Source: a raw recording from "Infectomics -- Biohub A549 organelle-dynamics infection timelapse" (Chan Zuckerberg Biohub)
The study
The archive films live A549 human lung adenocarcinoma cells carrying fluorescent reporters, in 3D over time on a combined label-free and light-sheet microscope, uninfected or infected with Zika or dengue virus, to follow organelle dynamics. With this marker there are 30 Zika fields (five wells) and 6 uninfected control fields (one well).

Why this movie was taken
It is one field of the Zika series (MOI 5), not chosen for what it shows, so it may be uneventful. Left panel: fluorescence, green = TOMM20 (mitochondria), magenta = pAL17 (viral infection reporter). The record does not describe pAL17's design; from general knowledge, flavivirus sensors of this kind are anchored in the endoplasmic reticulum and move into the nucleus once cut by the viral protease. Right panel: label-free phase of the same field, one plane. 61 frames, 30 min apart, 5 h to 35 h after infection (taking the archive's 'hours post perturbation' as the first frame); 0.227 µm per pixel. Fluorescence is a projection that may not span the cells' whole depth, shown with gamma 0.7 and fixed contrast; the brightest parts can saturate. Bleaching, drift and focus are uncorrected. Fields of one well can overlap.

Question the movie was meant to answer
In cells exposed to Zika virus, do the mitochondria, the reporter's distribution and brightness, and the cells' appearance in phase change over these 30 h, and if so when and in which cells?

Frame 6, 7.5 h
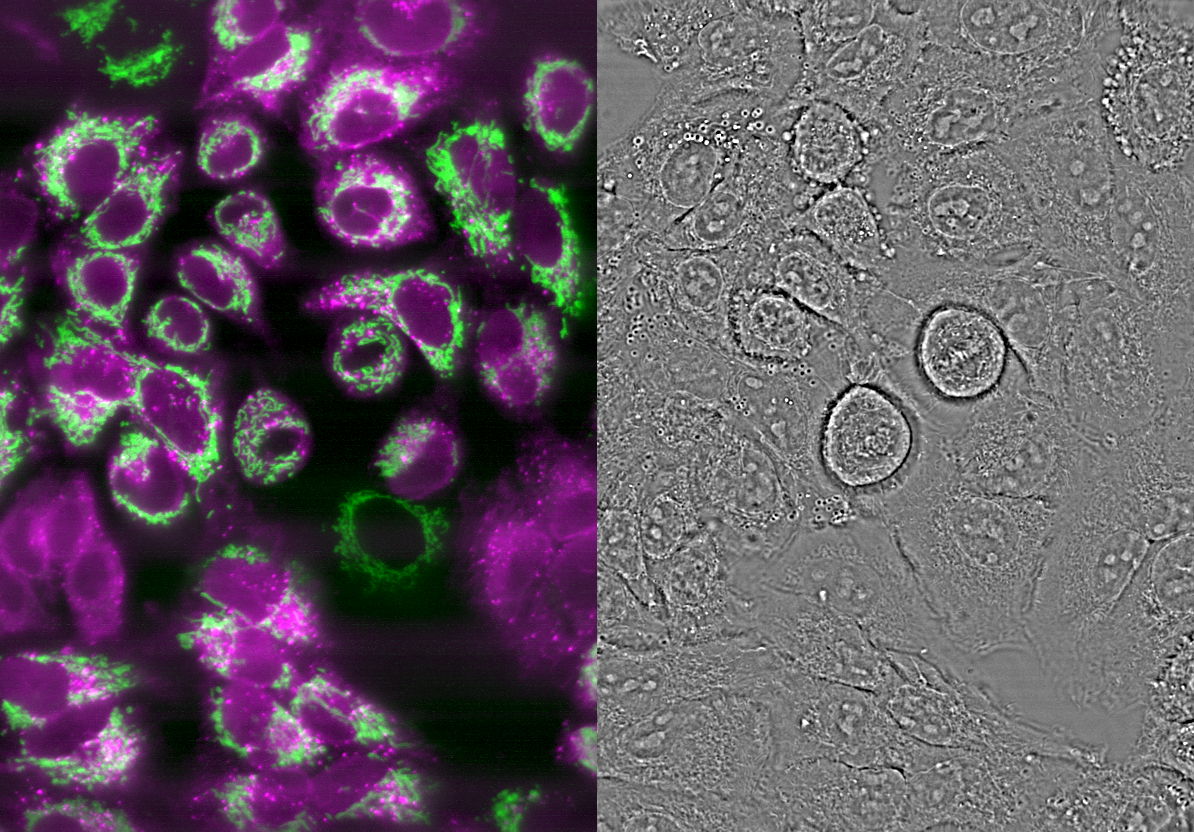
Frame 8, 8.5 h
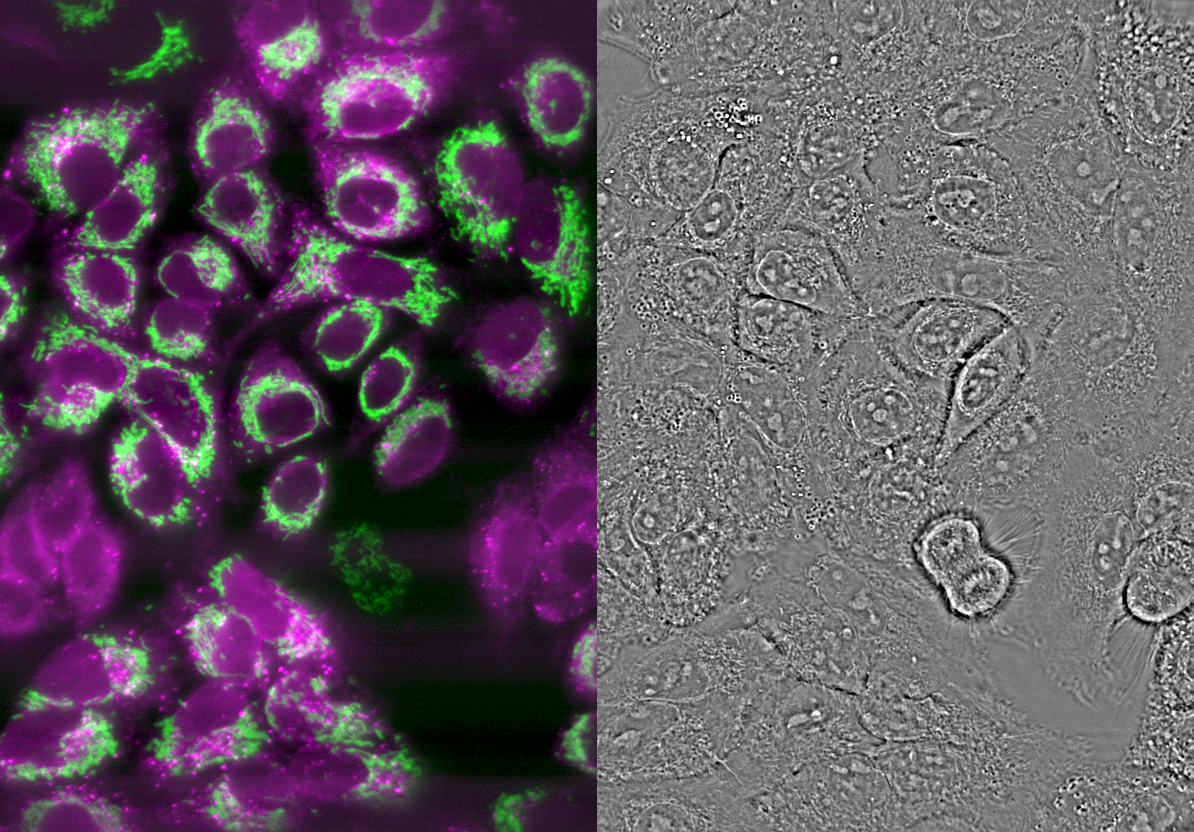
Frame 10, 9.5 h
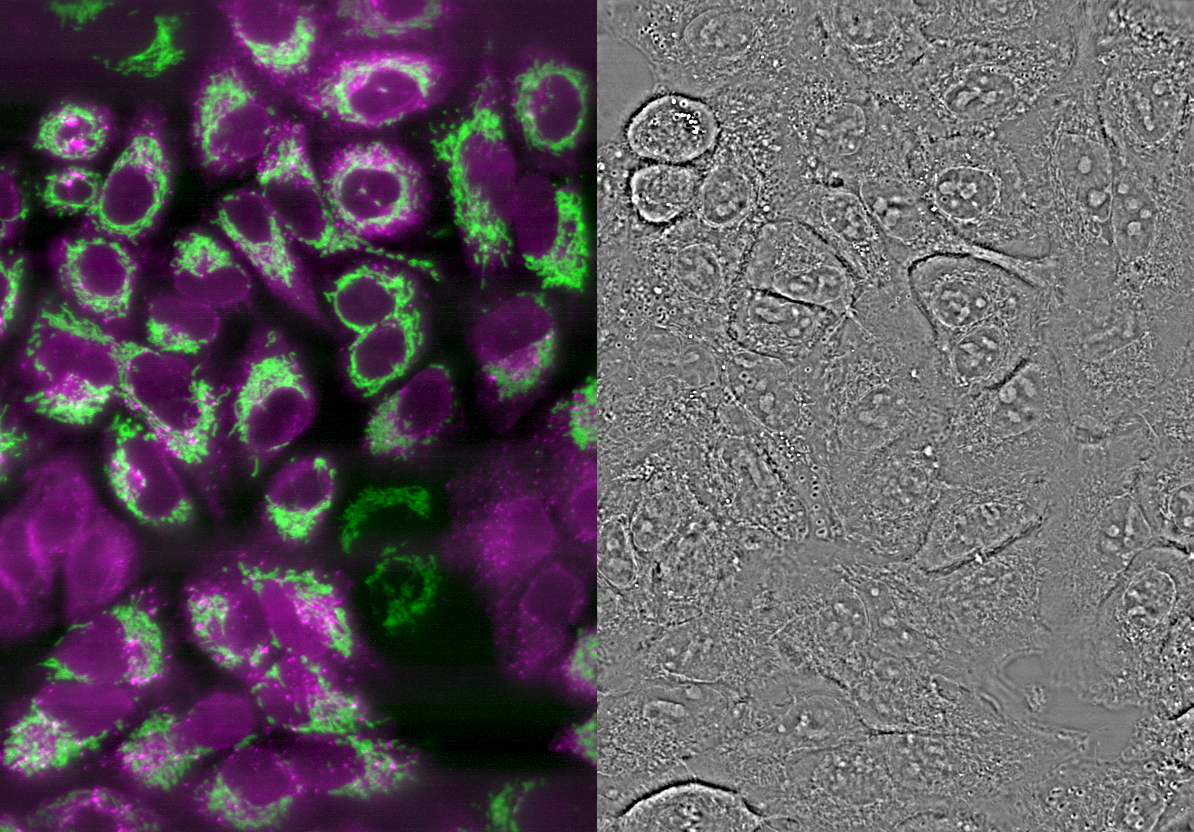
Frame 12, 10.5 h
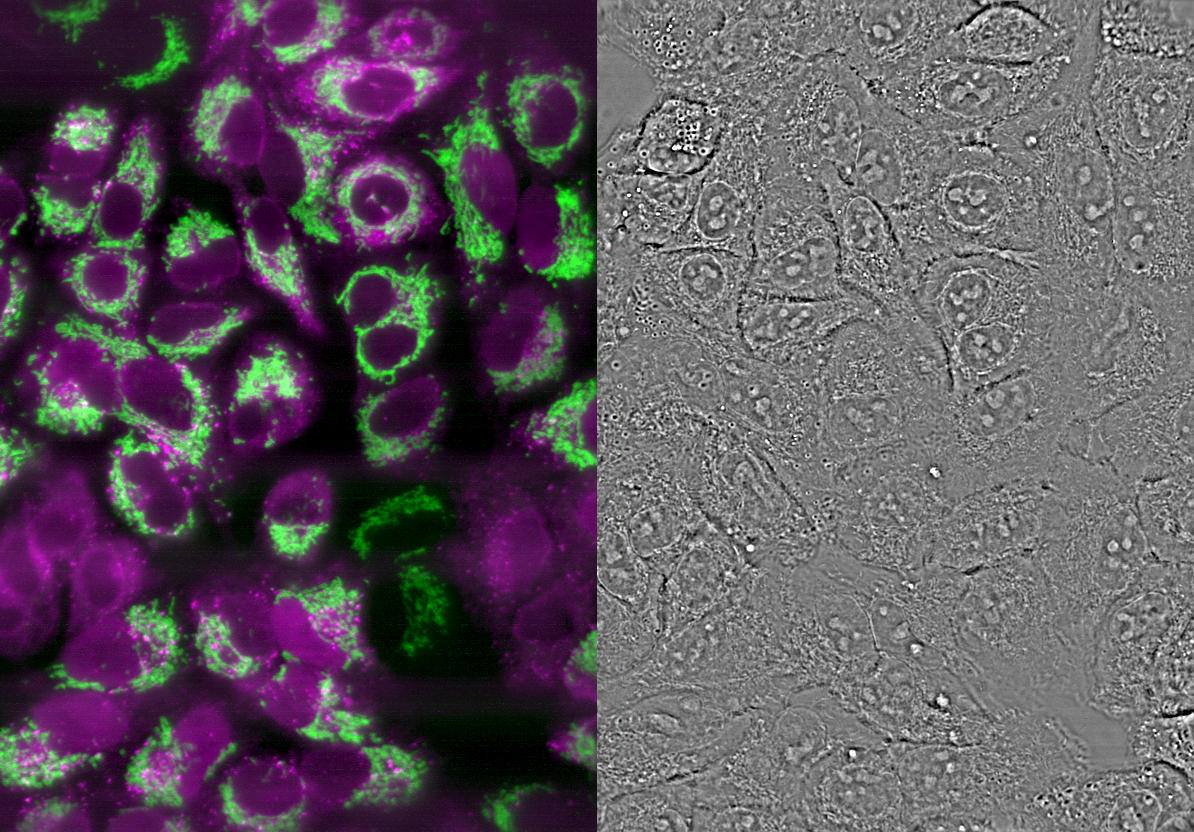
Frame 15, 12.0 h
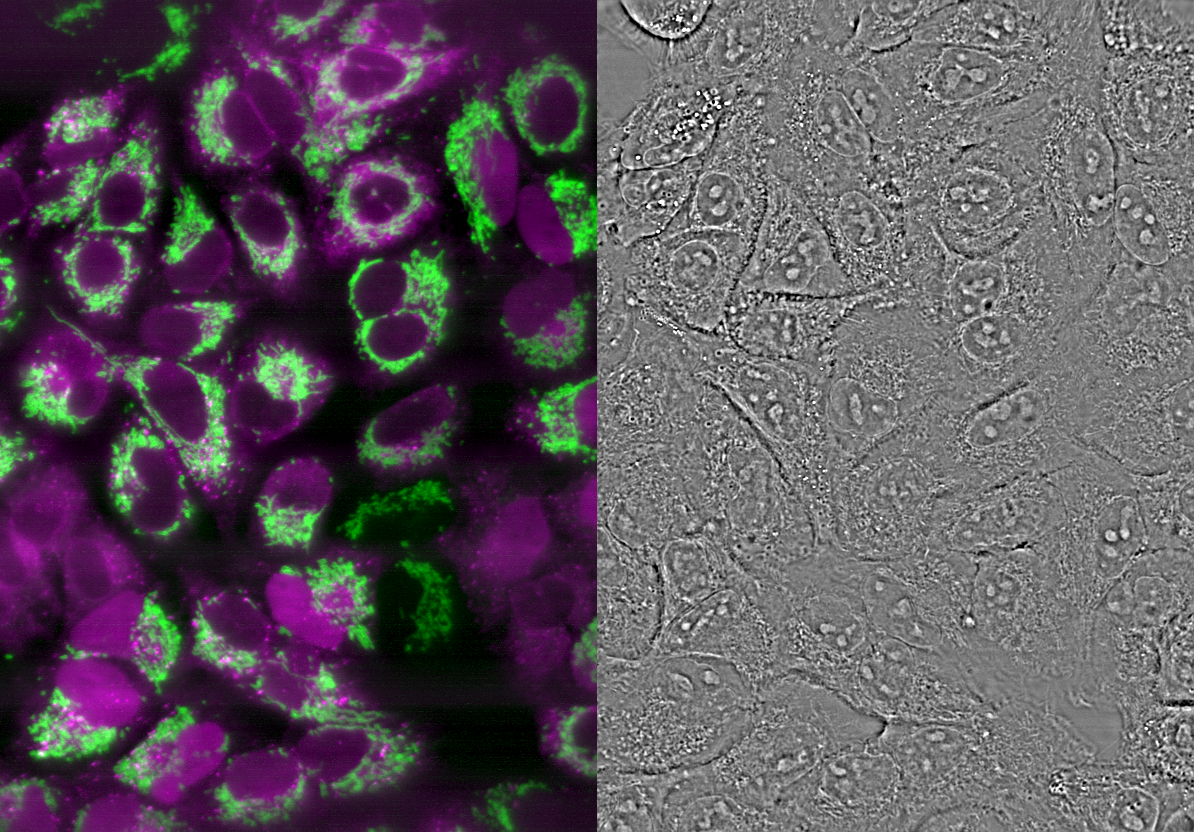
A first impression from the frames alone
Possible binucleate cell from a division that furrowed and then reversed, followed into late reporter conversion. Seen: the metaphase cell gives two bodies with a refractile border at 8.0-8.5 h and two separate mitochondrial rings at 8.5-9.0 h. From 9.5 h the nuclei press together, phase suggests one common outline, and the pair shares one mitochondrial mass on one side until late in the movie. Other sister pairs here move apart and place their mitochondria on opposite outer sides. The notes count this as a normal division and later treat the pair as abutting nuclei without linking the two. Inference: abscission failed or the daughters re-fused. This is too early, and the reporter too dim, to blame Zika, but it would give a tetraploid cell to compare with its neighbours. Two tightly apposed sisters remain possible.

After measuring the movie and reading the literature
Dividing cell likely rejoins, leaving two nuclei
One lung cancer cell in a Zika-exposed culture split almost completely into two, then within half an hour looked like a single cell with two nuclei, stayed that way for about 24 hours, and later showed the infection signal in both nuclei at nearly the same time.

What could not be tested comes first: no membrane marker, midbody marker or 3D stack was available, so continuous cytoplasm is inferred. The claim concerns 1 cell.

A metaphase cell at 7.5 h divides, and from 8.0 to 9.0 h there are two bodies with separate mitochondrial rings and a strong phase border. Their nuclei move apart to 14.9 um. At 9.0 h the border is fading on one side; at 9.5 h it has gone, one outline encloses both nuclei, and mitochondria run past both. The dark border falls from -110, -84 and -76 grey levels to -23 in one frame and stays between -16 and -28 in 16 of 16 sampled frames to 26 h, while midplane mitochondria jump from about 0.1 of the local mean to 1.0. The nuclei travel together to 34 h.

The serious rival is sisters pressed together. The numbers alone do not exclude it: 6 of 28 frames from three comparison pairs match the target on both measures, 5 of them from one control pair that remains uncertain. The pictures argue against it. In a pair from the same movie that also touched, a reporter line stayed between the nuclei, mitochondria stayed on opposite sides, and the border returned before they parted. A control pair kept a line between touching nuclei. I put a binucleate cell at about 85%. Furrow regression before abscission is the likely but untested mechanism.

The movies are projections, one phase plane and 30 min sampling. A projection could lay one sister's mitochondria over the other and hide a tilted membrane, so it could produce part of the late appearance; it would not easily produce the joint change of both channels in one frame.

Later both nuclei gain reporter with half-rise near 25 h, at a ratio of about 0.7 that had varied from 0.51 to 1.37 earlier, and a vacuolated, mitochondria-poor zone appears between them at 27-31 h. Near-simultaneous gain proves nothing about shared cytoplasm, because separate sisters show it.

By eye this was 1 of about 27 divisions in three Zika fields and 0 clear of about 20 in two control fields, too few for a rate; an uninfected field holds a multinucleate cell. Zika protease can cleave Septin-2, but this failure precedes the cell's nuclear reporter rise by about 12 h, so a viral cause is not supported.

Daughters rejoining into binucleate cells are already documented by time-lapse (PMC4891019). The record has no paper. The event is probably real but ordinary.

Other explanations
1) Two tightly apposed or overlapping sisters (about 14%). For: comparison pairs reach the target's phase values in 10 of 28 frames and its midplane values in 12 of 28; control A2_0002 f40 does both in 5 of 9. Against: in the main-movie pair dividing at 18 h a reporter-bright line lay between the nuclei, mitochondria stayed on opposite outer sides, the border returned (-56 to -74) and they parted; control f13 kept a membrane line visible by eye; f40 showed a border again (-39, -37) at two later frames. The target was in range in 16 of 16 frames.
2) Completed abscission then true cell fusion (about 3%, inside the 85%): short interval argues against; untested without a midbody marker.
3) Focus or projection artefact for the change itself (about 1%): phase and TOMM20 change in the same frame while neighbours do not.
4) Zika as cause of the failure (about 3%): Zika protease cleaves Septin-2, but no nuclear reporter rise here until about 20 h, and no second case in about 26 other divisions in Zika fields.
5) Near-simultaneous reporter rise as proof of shared cytoplasm: not diagnostic; separate sisters dividing at 24 h both convert too.

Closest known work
Nearest opened: PMC4891019 (passages). Time-lapse of RPE-1 and LC-HK2 cells (LC-HK2 is a lung cancer line, general knowledge) whose daughters approach and fuse into one binucleate cell, e.g. after 7 h in cytokinesis. Same event; there chrysotile-induced and slower. What is left as new: only that this cell was later followed through reporter conversion.
PMC5355243 (abstract only): live imaging of binucleate bronchial cells from cytokinesis failure with asbestos.
PMC5438690 and PMC13147676 (abstracts only): failed mitosis in spheroids; spontaneous binucleation in mouse fibroblasts.
PMC13392929 (passages opened): review; Zika NS2B3 cleaves Septin-2 with failed cytokinesis (citing Li 2019, not opened) and Kinesin-5. Timing here argues against that cause.
PMC9640912 (passages opened): ER-anchored flavivirus reporter moving to the nucleus in live cells; the passages returned do not mention binucleate cells.
PMC9555206 (abstract only): Zika-induced vacuoles.

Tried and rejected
Midplane mitochondria and phase-line values as stand-alone tests: both overlap with comparison sisters (12 and 10 of 28 frames, both together 6 of 28), partly through neighbours' mitochondria, so only the sudden joint change and its persistence are used. Reporter synchrony as a test: rejected. Main-movie division at 18 h as a second case: rejected, the pair separates. B4_0001 division at 12.5 h: rejected, one half later shrinks alone. Control A2_0002 f40 (24.5 h): probably separate overlapping sisters, not certain. Comparing infected and control rates: not possible with one event.

